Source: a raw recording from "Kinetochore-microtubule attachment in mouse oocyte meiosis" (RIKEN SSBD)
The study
The authors examine how the stability of kinetochore-microtubule attachments is regulated in space and time during meiosis I in mouse oocytes, and the part played by kinases and phosphatases.

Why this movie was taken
It is one of several recordings of oocytes expressing different PP2A regulatory subunits (PR72, B55 or B56), each fused to three mEGFPs, apparently to compare where they localise; that purpose is inferred. Here the subunit is PR72 ("B2alpha" in the file name). Left panel: green is the fusion, magenta is H2B-mCherry (chromosomes), confocal, maximum projection of 17 planes 1.5 µm apart, so depth is lost. Right panel: transmitted light, middle plane only. No drug or other treatment is stated. 60 frames, about 15 min apart, 0 to 887 min; the meiotic stage at the first frame is not recorded. Field 30 µm; 0.068 µm per pixel in the stated raw scale. Jumps of the whole field are probably the microscope re-centring on the chromosomes. Images are smoothed, gamma 0.8, with one fixed contrast per channel, so a weak channel can show mostly background; bleaching is uncorrected.

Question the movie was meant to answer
Where is the PR72 fusion relative to the chromosomes over the recording, and does its distribution change?

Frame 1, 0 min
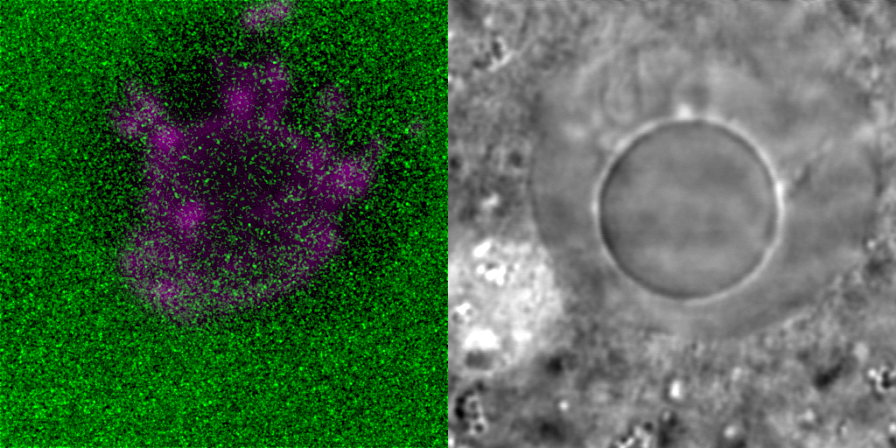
This is a fully grown mouse oocyte still in prophase I arrest: its nucleus, the germinal vesicle, is intact. Transmitted light shows smooth nucleoplasm about 23 µm across, bounded from granular cytoplasm, around a nucleolus about 12 µm wide. H2B-mCherry marks chromatin gathered over and around the nucleolus, with clumps extending into the nucleoplasm. The chromosomes are not yet individualised bivalents, and there is no sign of a spindle.

In mouse oocytes generally, resumption of meiosis through CDK1 activation breaks down this envelope. Bivalents condense, a spindle assembles without centrosomes, and kinetochore-microtubule attachments stabilise over hours before homologues separate and a polar body forms. Kinases such as Aurora B/C destabilise attachments, and phosphatases counter them. PP2A's regulatory subunit directs where the enzyme acts; B56, for instance, is known to reach kinetochores. This recording asks whether PR72 does so too.

For now, the PR72 fusion signal is higher in the cytoplasm and low in the nucleus, with no focus on chromatin. The signal is grainy, so some may be autofluorescence or detector noise, and projection adds cytoplasm over the nuclear edge. The nuclear deficit suggests PR72 is kept out by the envelope, so its access to chromosomes can be judged better after breakdown.

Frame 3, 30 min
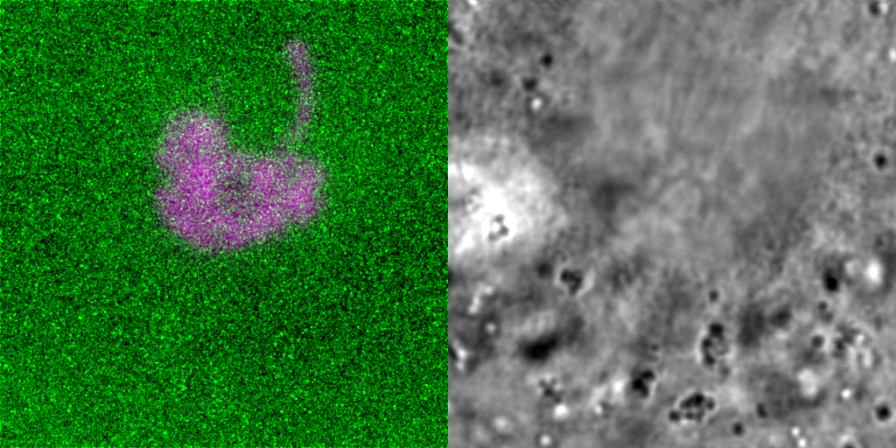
The oocyte has resumed meiosis: its germinal vesicle broke down between 15 and 30 min. At 15 min the nuclear boundary and nucleolus were still intact; by 30 min both are gone from transmitted light, leaving a patch of smooth, granule-poor cytoplasm where the nucleus probably was. CDK1 activation is the likely trigger, since it phosphorylates lamins and nuclear pore proteins and also drives nucleolar disassembly.

The chromatin has drawn together from about 17 µm across to a mass about 11 µm wide, and H2B-mCherry is brighter as the DNA packs more densely. One strand about 7 µm long still trails out, probably a bivalent not yet gathered in. Individual bivalents cannot be resolved, and a spindle cannot be judged without a microtubule marker.

PR72 has lost its nuclear deficit and now spreads almost evenly, which supports the envelope having kept it out. It can reach the chromosomes but shows no clear enrichment there; signal over them may simply be projected cytoplasm.

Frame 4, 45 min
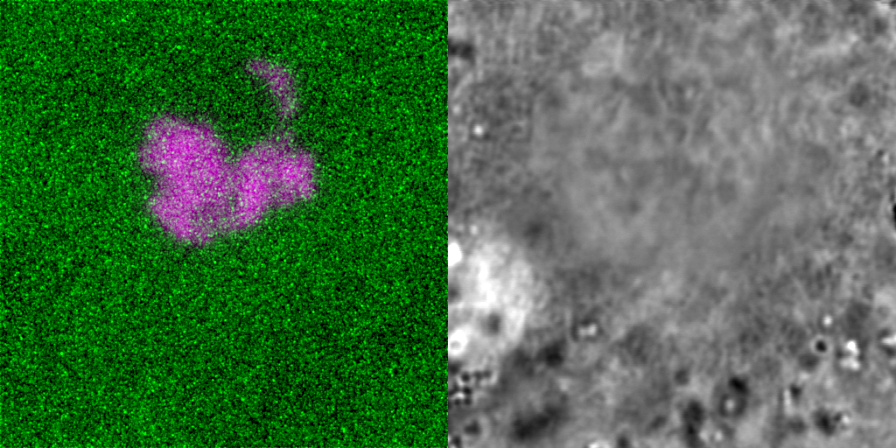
The chromatin is still compacting about 15 to 30 min after breakdown, more slowly than during breakdown itself. The mass stays about 11 to 12 µm across, but its central gap has closed, its lobes have become more distinct and H2B-mCherry is brighter, as expected if the DNA is packing more tightly. Condensin-driven condensation is the probable cause. The trailing strand has shortened from about 7 to 5 µm, so it is probably being condensed or drawn in, although projection could also shorten it if it tilted in depth. Individual bivalents still cannot be resolved.

The chromosomes lie within a granule-poor zone that persists where the nucleus was. This could be leftover nucleoplasm or early microtubules excluding organelles; in mouse oocytes generally, microtubules begin to gather around the chromosomes at this stage, but none are labelled here.

PR72 remains evenly spread, with no foci or enrichment on the chromatin. Free access to the chromosomes has therefore not yet led to visible recruitment, though a small kinetochore pool could be hidden by the noise.

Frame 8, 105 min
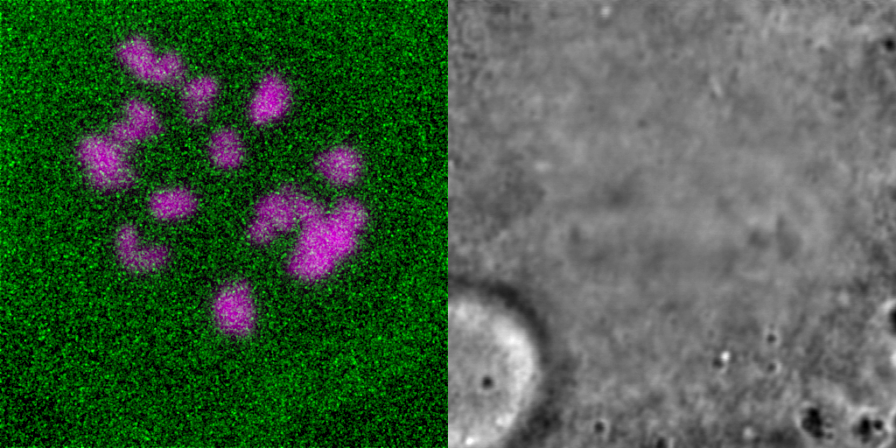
The oocyte has moved into prometaphase I: its compact chromatin has come apart into individual chromosomes that spread outward. Lobes parted by 60 min and most bodies separated by 90 min. By 105 min about a dozen bodies or clusters, many 2.5 to 3.5 µm across and probably single bivalents, occupy a region about 20 µm wide, while one larger cluster has yet to resolve. The stray strand condensed into a separate body instead of being drawn in.

Condensation alone would not disperse chromosomes this far. In other mouse oocytes, microtubules gather into a ball and push chromosomes toward its surface before the spindle becomes bipolar. The sparse centre here fits that, and the widened granule-poor zone may be microtubules excluding organelles, though none are labelled. There is no metaphase plate yet.

PR72 forms no paired foci on these better separated chromosomes, which weakens the case for a strong kinetochore pool. Its signal is about 20% weaker over and among the chromosomes than in cytoplasm 5 to 8 µm away, more than noise can explain, so the chromosomes and probably the microtubule-rich zone displace part of it.

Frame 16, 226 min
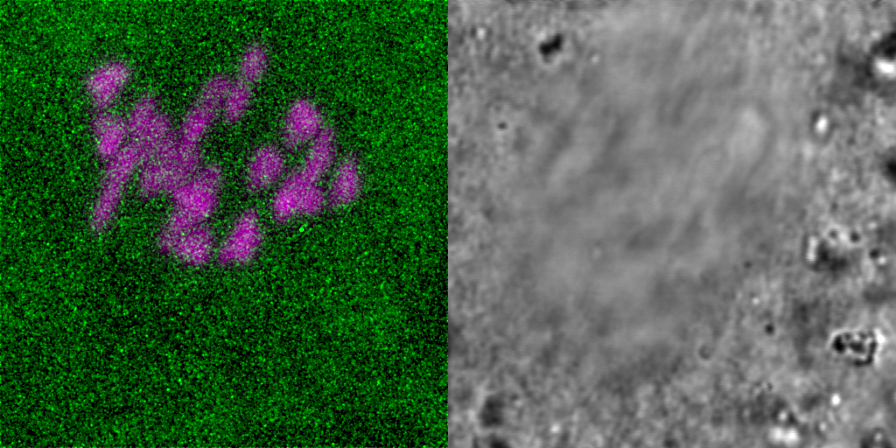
The oocyte has probably converted its microtubule ball into a bipolar spindle. The bivalents stayed scattered until about 165 min, then by 180 min had gathered into a broad band about 20 µm long, many of them stretched parallel to one another across it. Such shared orientation suggests opposing pull on homologous kinetochores, with the spindle axis running along the stretched bivalents. By 210 min single bodies were about 5 µm long and under 2 µm wide, while the granule-poor zone showed streaks along the same axis, either fibres or the bivalents themselves.

Alignment is not secure: at 226 min several bivalents are tilted or displaced along the axis and there is no tight plate. In mouse oocytes generally, attachments remain labile at this stage, about 2.5 to 3.5 h after breakdown, which could explain this.

PR72 shows no paired foci at the ends of stretched bivalents, where kinetochores should lie; one bright speck beside a chromosome is unpaired. Slightly weaker signal around the chromosomes may mean partial exclusion from the spindle region.

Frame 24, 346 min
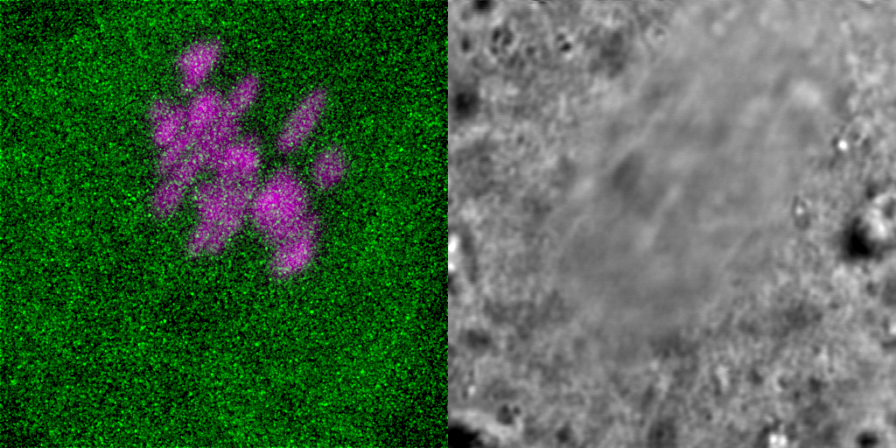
The bivalents are congressing, but the oocyte has not made a tight metaphase plate. At 256 min they briefly lay in two clusters parted by a clean cleft along the inferred spindle axis. The cleft closed by 271 min, so this was not anaphase; bivalents had probably been sitting on either side of the equator. By then they formed a narrower, roughly 20 µm band across the spindle axis. The band stayed long until 301 min, with one bivalent at its far end, then shortened to about 17 to 18 µm by 331 min. Spindle turning could contribute to this in projection.

Many bivalents remain stretched along the same axis as the streaks in the elongated granule-poor zone, one still nearly 5 µm long, which supports a bipolar spindle pulling homologous kinetochores. At 346 min two still lie about 4 to 5 µm off the band, so forces on them are probably unbalanced or their attachments are still being corrected. No homologues have separated some 5.3 h after breakdown; in mouse oocytes generally, anaphase usually comes later.

PR72 remains diffuse and weaker around the chromosomes, without persistent paired foci, so partial alignment has not brought visible kinetochore recruitment.

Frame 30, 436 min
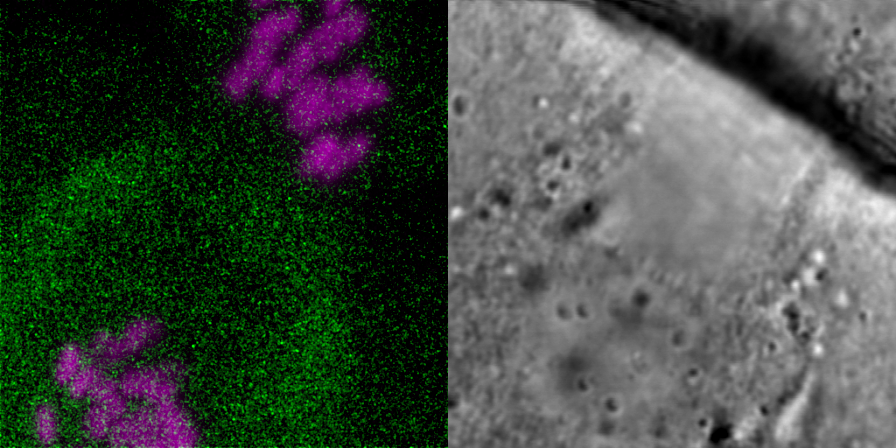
The oocyte has entered anaphase I: its homologues separated between 421 and 436 min, about 6.5 to 7 h after breakdown. First, the two stray bivalents joined the band by 376 min, and up to 421 min many bivalents stayed stretched in parallel, along the streaks of the granule-poor zone, without a truly tight plate. By 436 min two chromosome groups lie roughly 24 µm apart along that axis, confirming a bipolar spindle. APC/C-driven separase activity probably cleaved arm cohesin.

The outer group overlaps the oocyte edge, probably where the first polar body will form or is forming; the inner group lies deeper in the cytoplasm. The smooth zone between them is probably the anaphase spindle. Its move to the cortex was hidden by the re-centred field.

PR72 remains cytoplasmic, brighter in arcs around the inner group and very weak at the outer one, with no foci on either. Its overall dimming cannot be read as loss, because intensity fluctuated between frames and the field has shifted.

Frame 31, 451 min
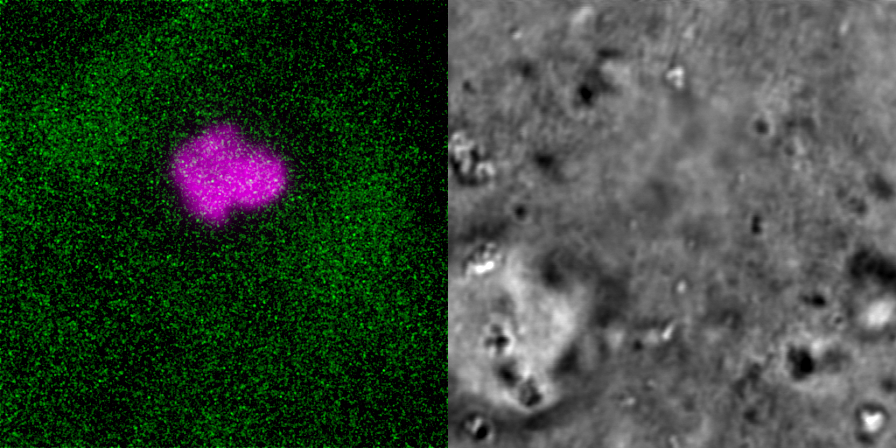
The oocyte has probably moved into late anaphase or telophase I: at least one separated chromosome set has collapsed into a compact clump. The two groups of distinct bodies at 436 min are replaced in view by a single lobed mass about 8 by 7 µm, in which individual chromosomes no longer show. H2B-mCherry is brighter, as expected when chromosomes pack side by side at a spindle pole, although a change in depth could add to this. The other set is probably outside the re-centred field, but overlap in projection is not excluded. Granular cytoplasm around the mass and the absence of a nearby oocyte edge suggest this is the retained set. Polar body extrusion cannot be confirmed; the smooth, curved region nearby is of uncertain identity.

PR72 stays diffuse, higher in cytoplasm flanking the mass and weaker in the zone around it. Specks over the chromatin resemble the surrounding noise, so this packing brings no clear recruitment.

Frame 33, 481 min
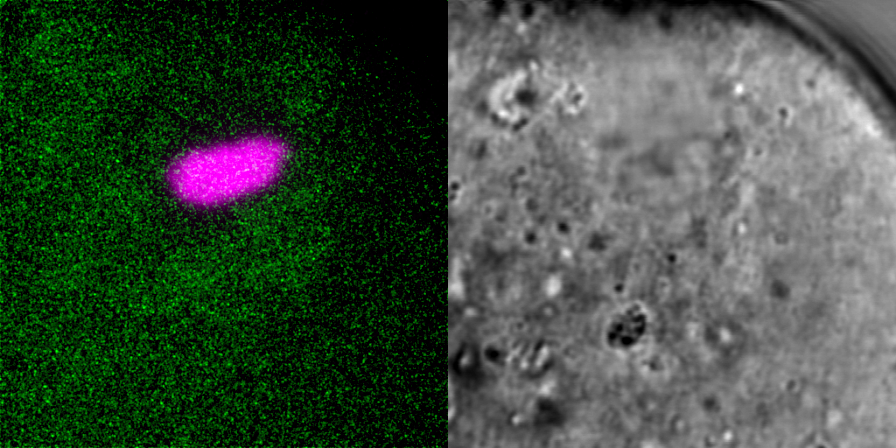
The oocyte has packed its retained chromosome set into a flat plate, consistent with telophase I or the start of meiosis II. The lobed mass became a notched bar by 466 min, then a smooth body about 8 by 4 µm by 481 min. Closer packing or rotation to an edge-on view could produce this. H2B-mCherry stays bright without decondensing; mouse oocytes generally skip interphase and rebuild a spindle directly.

The oocyte edge now lies roughly 8 to 10 µm from the chromatin, so its earlier absence was weak evidence for the retained set; the granular cytoplasm surrounding these chromosomes is better support. A granule-poor zone extends from the plate toward the edge, roughly across the plate's long axis. It is probably remnant anaphase spindle, or an early meiosis II spindle. No polar body or second set is in view.

PR72 remains cytoplasmic, somewhat stronger on the plate's inner side and weaker around it toward the cortex. Specks over the chromatin show no persistent kinetochore pattern.

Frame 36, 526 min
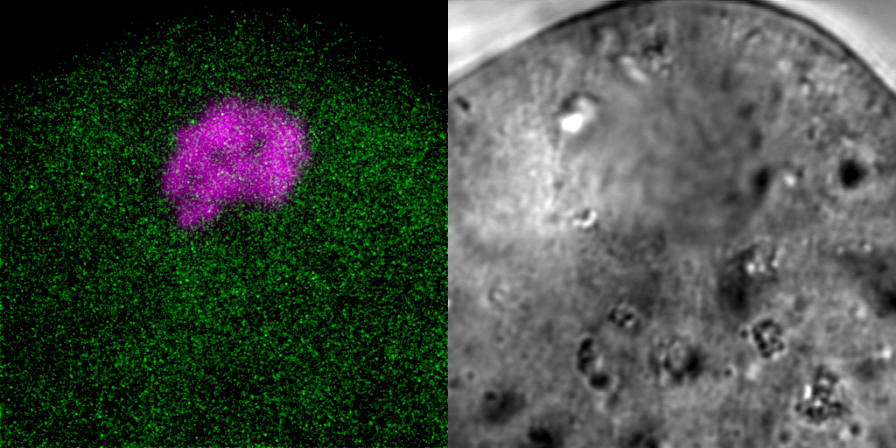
The oocyte is loosening its retained chromosome set, probably passing from a brief interkinesis toward prometaphase II. By 496 min the plate appeared as a nearly round body about 7 µm across, as expected of a flat disc turned face-on; that favours rotation over shape change, and packing in the earlier edge-on view. Between 511 and 526 min the chromatin then spread from about 8 to 10 µm, became patchy and gained a deep notch. H2B-mCherry dims locally while its total stays nearly constant, so the same chromatin is spreading out rather than bleaching or leaving focus.

Chromosomes may be separating as microtubules reorganise around them, or the chromatin may be partly decondensed. In other mouse oocytes, interkinesis with partial decondensation begins about 40 min after anaphase I onset and lasts about 40 min (PMC6680117), close to the timing here. No nuclear boundary or nucleolus suggests a full return to interphase. The chromosomes occupy a smooth, granule-poor zone beneath the cortex, which could house a forming spindle. No bipolar axis, second set or polar body is evident.

PR72 remains cytoplasmic and now reaches almost to the chromatin: it is strongest beside the mass and only about 10% weaker over it, so the dim zone around the packed chromosomes has largely gone. It forms no paired foci, so this rearrangement brings no visible kinetochore recruitment.

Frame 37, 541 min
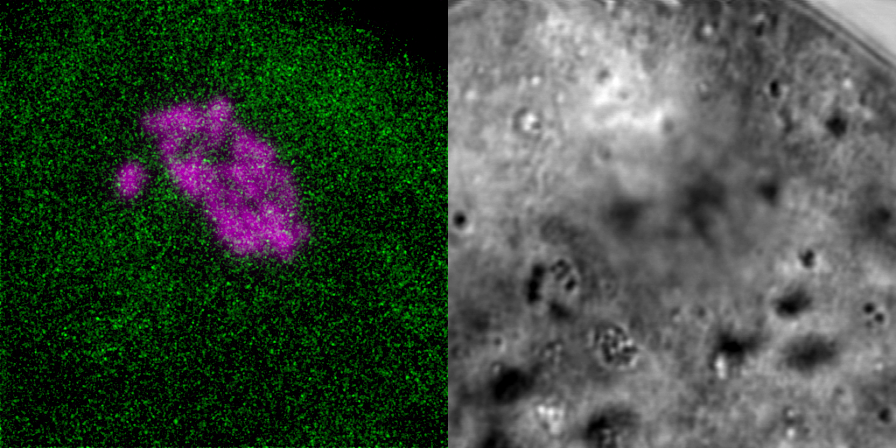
The oocyte is probably in prometaphase II: its retained chromosomes are coming apart and spreading into a band. Within 15 min the notched mass, about 10 µm across, became an elongated group about 13 by 6 µm with gaps inside and lobed edges, and one body about 2 to 2.5 µm wide now lies 1 to 1.5 µm clear of it, on the side away from the nearest oocyte edge. This favours separation of condensed chromosomes, so any partial decondensation at 526 min was brief or slight.

The separate body is probably a dyad not yet drawn in by stable attachments, though a single chromatid is not excluded. The band runs roughly parallel to the oocyte edge, perhaps an early plate across a forming spindle, but a disc tilting toward an edge-on view could look similar. No spindle axis is resolved.

PR72 is now brighter in the cytoplasm between the band and the edge, a shift that depth or re-centring could explain. It is nearly even right up to the chromosomes and about 10% weaker over them, with no foci on the band or the isolated body.

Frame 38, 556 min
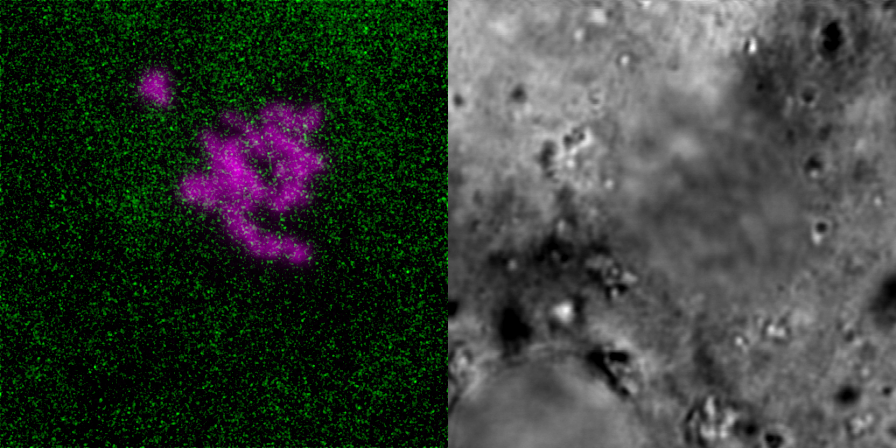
The oocyte is still reorganising its retained chromosomes, probably in prometaphase II, and has not aligned them. The band has become an open ring of lobed bodies about 10 µm across with a gap near its centre, plus a curved arm about 6 µm long that is probably several dyads end to end. Clearer lobes support individual condensed chromosomes over decondensation. The ring could be dyads around a forming spindle seen partly end-on, so rotation may explain much of the change; the early plate suggested at 541 min is not confirmed.

The presumed same isolated dyad now sits about 3 µm from the group, up from 1 to 1.5 µm, so it has parted further instead of being drawn in. It may lack stable attachments or be moving toward a spindle pole: in other mouse oocytes a few dyads travel that way early in prometaphase II before congressing (PMC6680117). Projection could also alter the gap.

The chromosomes remain in smooth, granule-poor cytoplasm without a resolved spindle axis. A large smooth, rounded structure nearby contains no chromatin in view, so it cannot be called the polar body.

PR72 stays diffuse and cytoplasmic, with no foci on the ring, arm or isolated body.

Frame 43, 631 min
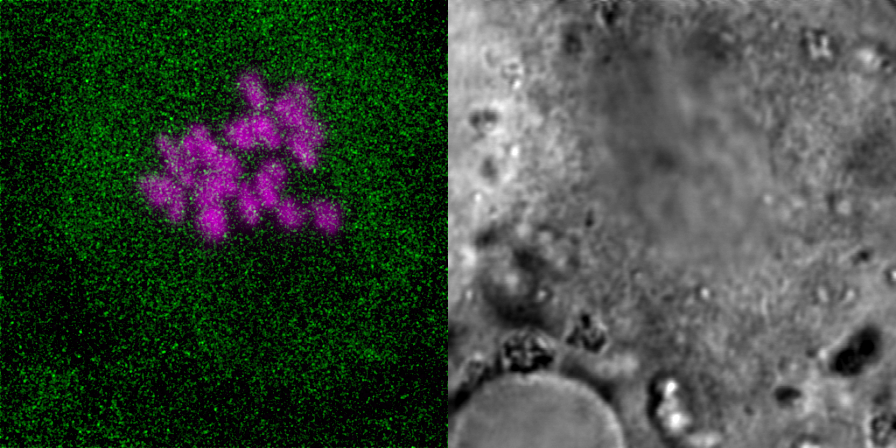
The oocyte has resolved its retained set into individual condensed chromosomes but not aligned them, consistent with prometaphase II. The ring broke into separate clusters by 571 min. By 586 min roughly 15 to 18 bodies, many 1.5 to 2 µm wide, were spread over about 13 by 15 µm. With overlap, that fits the 20 dyads expected after homologue separation, and makes decondensation very unlikely. The isolated dyad is no longer set apart from 571 min, so it was probably drawn in or the others spread out to it.

From 601 min several bodies were elongated roughly in parallel, suggesting microtubule forces along a shared axis. By 631 min they lie closer together, over about 14 by 11 µm, but outliers remain and no plate has formed about 3 h after anaphase I. The broad granule-poor zone around them may house the spindle, though its axis is unresolved.

PR72 has become unevenly placed around this zone. From about 601 min a collar of brighter cytoplasm surrounds the chromosomes and the smooth zone; at 631 min it is roughly two to three times brighter than deeper, vesicle-rich cytoplasm. Its persistence through field shifts argues against a change of depth alone. Signal is lower inside the smooth zone and about 25% lower over the chromosomes, so the spindle probably excludes it. In meiosis I, mouse oocytes pack ER-like vesicles and mitochondria around the spindle (PMC6959240), so PR72 may collect in such organelle-rich cytoplasm, or organelle autofluorescence may contribute. It shows no paired foci, even on well-separated dyads.

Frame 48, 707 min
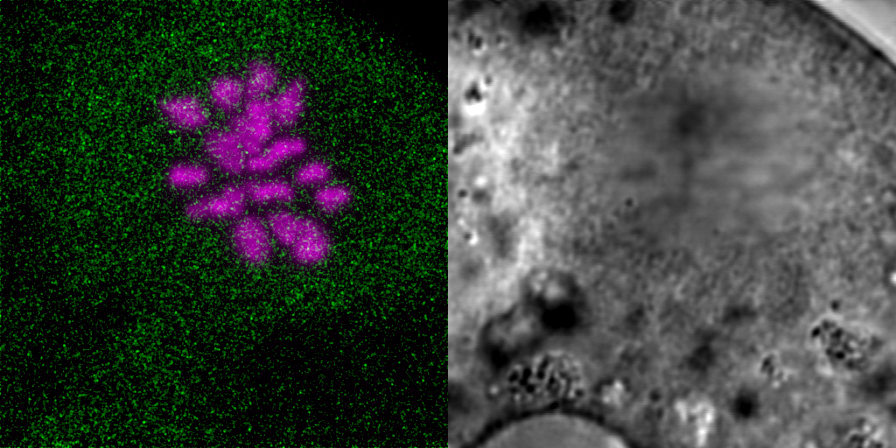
The oocyte has probably organised a bipolar meiosis II spindle, but its dyads are still moving and have not formed a metaphase plate about 4.5 h after anaphase I. In other mouse oocytes congression in meiosis II takes about 70 min (PMC6680117), so alignment is long delayed here. By 677 min the dyads lay in two loose files with a cleft between, yet by 692 min they were an open, ring-like scatter and by 707 min several filled the centre. The cleft was therefore not anaphase II; more likely, dyads around the spindle shifted, or the spindle turned in projection.

At 707 min many bodies, typically 2.5 to 3 µm long, are stretched roughly in parallel, matching newly visible streaks in the granule-poor zone. This suggests microtubules pulling sister kinetochores along a shared axis, oblique to the cortex 7 to 8 µm away. The dyads still span about 13 by 14 µm, so many are probably unaligned, perhaps with labile attachments.

PR72 is weakest over the chromosomes and smooth zone, strongest in the collar of finely granular cytoplasm around them, and drops at the border with the deeper, vesicle-rich cytoplasm. Its overall brightness fluctuates, but this pattern persists, and no paired foci appear at the dyads.

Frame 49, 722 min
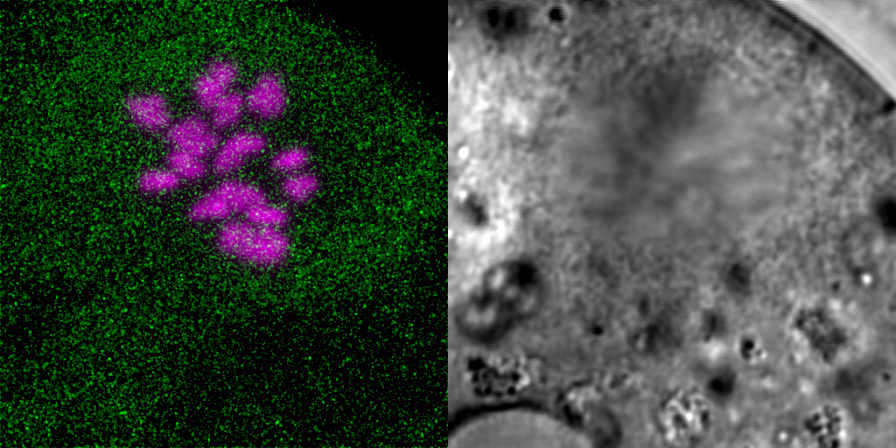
The oocyte is still in prometaphase II: it keeps its dyads within the probable spindle but has not aligned them. After allowing for a field shift of about 2 µm, most dyads hold their places relative to one another, and the set still spans about 13 by 14 µm. This is slow local adjustment rather than congression or anaphase.

The crowded centre has loosened, as its clump now lies roughly 2 µm farther to one side, while two bodies at the end of the group have closed up into one cluster. Such small, uncoordinated moves fit labile attachments being made and corrected, though spindle turning or overlap in projection could give the same view.

Several dyads remain elongated along a shared direction, and the granule-poor zone still shows faint streaks, so the inferred spindle probably persists. Its distance from the cortex has not clearly changed.

PR72 is somewhat brighter in the surrounding cytoplasm, within its earlier fluctuations, and remains weaker between chromosomes, with no paired foci.

